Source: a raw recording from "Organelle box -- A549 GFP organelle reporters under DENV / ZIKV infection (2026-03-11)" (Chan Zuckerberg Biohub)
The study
Live A549 human lung adenocarcinoma cells, each well carrying one GFP-tagged organelle marker, were imaged in 3D on a spinning-disk confocal every 6 h, either uninfected (two wells) or after dengue or Zika virus was added.

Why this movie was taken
It is one of 9 fields from the dengue well C6 with this marker; Zika (D6) and uninfected (A6, B6) fields share its layout and contrast. Nobody chose it for what it shows. Left panel: GFP-tagged GOLGA2, a Golgi apparatus marker, as a maximum projection that may miss part of the cells' depth, shown with gamma 0.7; the brightest parts can saturate. Right panel: label-free phase of the same field, one plane, reconstructed from brightfield. No channel reports which cells are infected. Four frames, at 0, 6, 12 and 18 h after the first; filming began a few hours after virus was added, dose not given. 0.353 µm per pixel. Cells can move, divide or detach unseen between frames. Bleaching, drift and focus are uncorrected. Fields of one well may overlap and are not independent replicates.

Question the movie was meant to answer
What, if anything, happens to the Golgi marker's distribution and brightness, and to the cells' shape and number, over 18 h in a dengue-exposed well?

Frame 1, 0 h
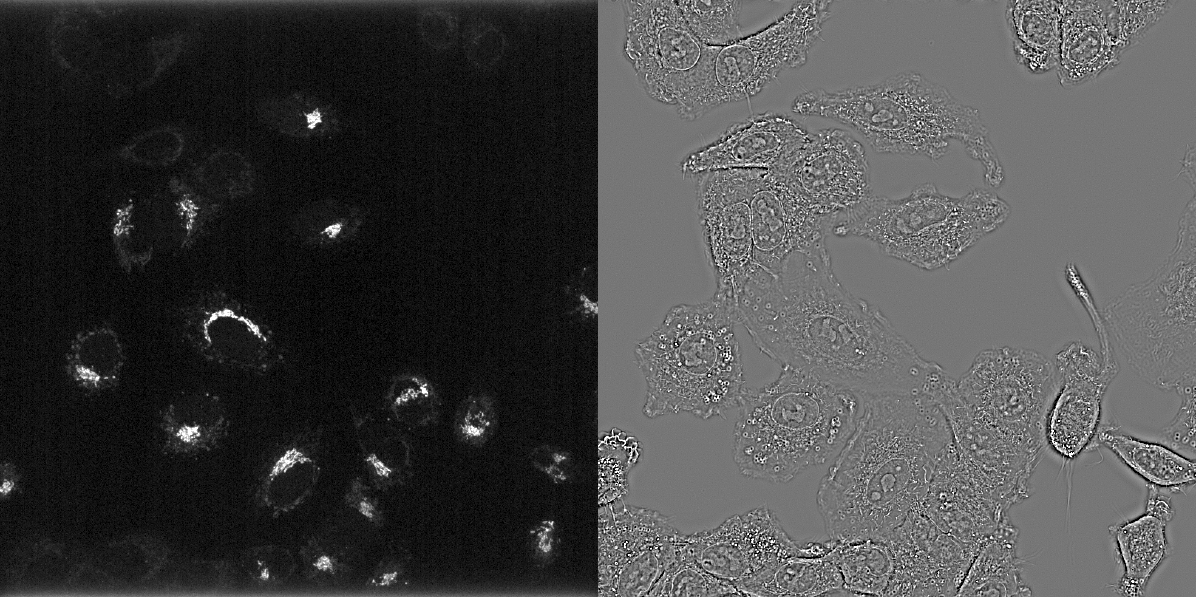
These are A549 lung epithelial cells carrying GFP on GOLGA2 (GM130), a matrix protein on the cis face of the Golgi. GM130 helps tether vesicles arriving from the ER and supports the organization of Golgi stacks, which microtubules and dynein gather beside the nucleus as a ribbon. Dengue is known to replicate on ER membranes, bud into the ER and leave through the Golgi, where furin cleaves its prM protein. The experiment therefore asks whether a cell exposed to this virus keeps its Golgi organized.

At this first time point, most labelled cells hold their Golgi together next to the nucleus. Two separate spindle-shaped cells have tight clusters, while a large, flat cell drapes its ribbon as an arc over one side of the nucleus. Other ribbons are looser, and scattered puncta around several of them may be small Golgi elements or ER-to-Golgi intermediates. Some cells show only a faint perinuclear haze, probably because they express little reporter.

Most cells are spread and attached, with clear nuclei and nucleoli, in patches separated by open space. A few are narrow and compact, and one at the field's edge looks rounded and blebbed. Virus was added hours earlier, so this is not a pre-infection baseline, and none of these differences identifies an infected cell.

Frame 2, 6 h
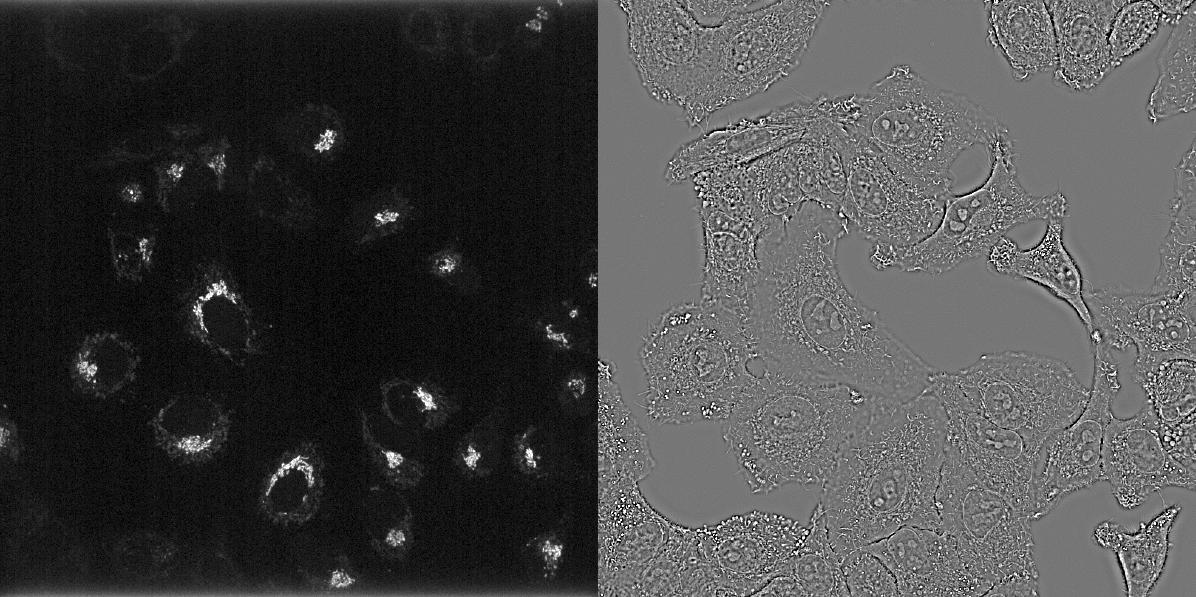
The cells remain attached and motile, and the Golgi is remodelled rather than uniformly dispersed. The large flat cell's smooth perinuclear arc has become a clumpier band that reaches farther down one flank of the nucleus. A neighbour's tight cluster has spread into a granular crescent, while another cell's loose band has gathered into a compact mass. These opposite changes fit normal ribbon turnover as the centrosome, microtubules and nucleus reposition, so they are not a clear dengue signature.

In the upper patch, two elongated ribbons give way to about four smaller clusters among small, crowded cells. Division probably explains this, since the Golgi disassembles in mitosis and daughters rebuild smaller ribbons, but fragmentation or migration unseen in the gap could contribute.

The two isolated spindle-shaped cells now contact neighbours, and cells have filled space on one side. The blebbed edge cell is no longer recognizable; it may have respread, moved or detached. No widespread cell loss or collapse of GM130 signal is visible.

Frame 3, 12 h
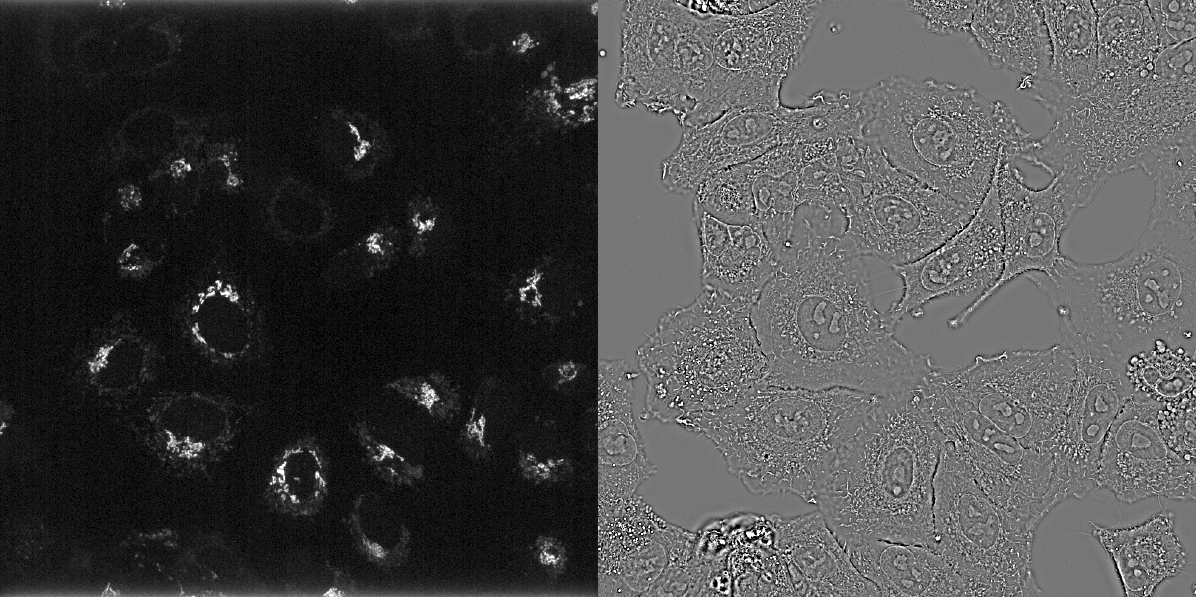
The cells keep spreading and closing gaps, while several Golgi ribbons open around the nucleus. The large flat cell's band has become separated clumps along the nuclear rim, and a lower cell's arc has lengthened from roughly 220° to 310° of its nucleus and broken into pieces. Progressive ribbon unlinking, or stretching as the cells flatten, could produce this; dengue is possible but not shown. Across the field each GM130 cluster now splits into more pieces, about 2.7 against 1.6 six hours ago. Other cells differ: the small clusters in the upper patch remain separate.

A broad cell now bridges open space near the upper right, its bright Golgi spread over many elements, with a few dim round GM130 bodies beside them. It probably advanced in from the edge, so this is not fragmentation seen happening. The upper of the two spindle-shaped cells has flattened into the sheet, and its compact cluster has drawn out into a strand. The lower one lies side by side with a smaller neighbour that carries a long process, and both of these keep juxtanuclear Golgi.

A cell at the right is now ringed by refractile vesicles or surface blebs, perhaps from stress, but its nucleus is still outlined and its small GM130 ring persists, so death is not shown. Strongly contrasted, bubbly masses in the lower patch and at the upper edge are more likely dying cells. Most cells remain attached.

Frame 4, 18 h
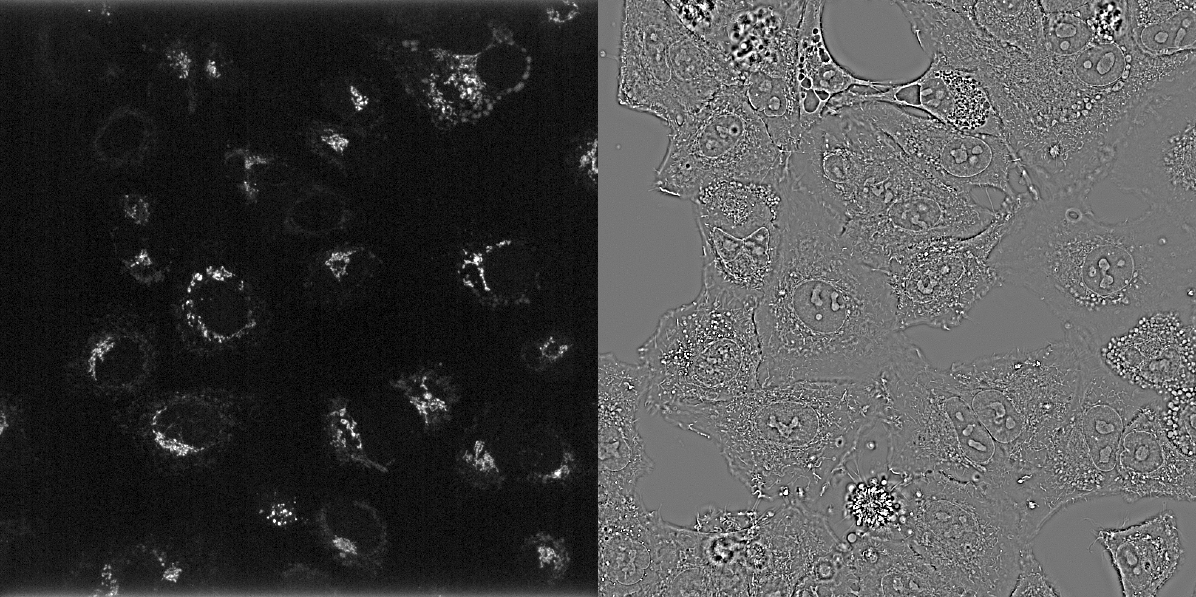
Cells have closed little more open space, but more of them are now dying. The clearest case is probably the lower cell whose Golgi nearly encircled its nucleus. Its neighbours are still in place while its nucleus is gone, and a rounded, bubbly body with only scattered GM130 puncta sits there, consistent with apoptotic rounding and Golgi breakup. More bubbly bodies now lie along the upper edge. Two attached cells there are heavily vacuolated, yet each keeps a compact GM130 cluster, so vacuolation does not require Golgi dispersal.

Living cells still vary. The large flat cell's Golgi has broken further, from about five pieces to eleven, strung around its intact nucleus, while other cells keep compact clusters. The broad upper-right cell has moved inward with its Golgi widely dispersed; dim round GM130 bodies line its nucleus and coincide with phase vesicles, perhaps lysosomes. The vesicle-filled right-hand cell is spread and attached with its GM130 ring intact.

Overall, total GM130 signal holds, but it is spread thinner: mean signal within the Golgi is about 27% below 0 h, and each cluster divides into about 3.6 pieces. In three uninfected fields over the same 18 h that mean fell only about 3 to 10% and ribbons did not break up further. Two other fields of this dengue well dimmed by about 23 to 25%, with a weaker or inconsistent rise in pieces. Dispersal and death therefore go with the dengue well, but with one such well and no infection marker, neither can be assigned to an infected cell.

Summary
GM130 (GOLGA2) helps capture incoming vesicles and organize Golgi stacks, which microtubules and dynein normally gather into a juxtanuclear ribbon. Dengue is known to bud into the ER and leave through this organelle. At 0 h, already hours after virus addition, most labelled A549 cells had compact clusters or arcs, though some were loose. By 6 h, ribbons were remodelling in opposite directions: some spread and others gathered. Smaller clusters in the crowded upper patch probably followed division. By 12 h, the large flat cell's arc had broken into perinuclear clumps, and a lower cell's Golgi nearly encircled its nucleus. Cells meanwhile migrated, spread and closed gaps, and the first bubbly, probably dying masses appeared in the lower patch and at the upper edge. By 18 h, a rounded body with scattered puncta occupied the lower cell's place, probably after its death; more bubbly bodies lay along the upper edge, beside two vacuolated cells. The flat cell survived with a beaded Golgi, and many neighbours kept compact ones.

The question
This movie answers partly. GM130 breaks up and spreads around the nucleus in some cells, most clearly in the flat cell (one main piece at 0 h, about eleven at 18 h), while compact clusters persist in others. Across the field, pieces per Golgi cluster rose from about 1.4 to 3.6. Total signal did not fall, but mean signal within the Golgi dropped about 27%, and saturation at 0 h may hide some of the drop. In three uninfected fields from two wells this mean fell only 3 to 10% and pieces per cluster did not rise, though a few cells with scattered Golgi were present there from the start. Two other fields of this dengue well dimmed by 23 to 25%, with smaller or inconsistent changes in pieces. Other work reports GM130 expansion in dengue-infected BHK-21 and Vero cells [PMC8648732], which fits. Cells came to cover about 84% of the field from 60%, much as uninfected cells did, so spreading is not a virus effect. Bubbly bodies went from none clearly seen at 6 h to about five at 18 h; they recur in the other dengue fields, while the uninfected fields showed at most one, at a corner. Net cell number is uncertain because cells enter, leave and may divide between frames. Dispersal and death thus go with the dengue well, but one well and no infection marker cannot prove the cause.

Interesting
1. Perinuclear Golgi beading may or may not precede death. The lower cell's broken ring at 12 h was followed by a probable corpse, whereas the flat cell stayed attached with a beaded Golgi, and the vacuolated cells kept compact Golgi. Confidence in a link is low. Imaging every 10 minutes with a caspase reporter and viral antigen staining, in infected and uninfected wells, would test it.

2. The broad upper-right cell has round, dim GM130-GFP bodies, first seen at 12 h and lining its nucleus at 18 h, where they match phase vesicles. They could be lysosomes holding degraded Golgi or reporter, or swollen Golgi membranes. The match is convincing, the identity is not. LAMP1 and endogenous GM130 staining, with autophagy inhibition, would separate these.

3. Large clear vacuoles fill two attached cells near the upper edge at 18 h; similar cells occur in another field of this dengue well and in none of the three uninfected fields examined. This could be ER swelling, as in paraptosis [PMC11546839], or swollen endosomes. Vacuolation is clear, its cause unknown. ER and endosome markers plus viral NS3 or double-stranded RNA staining would test it.

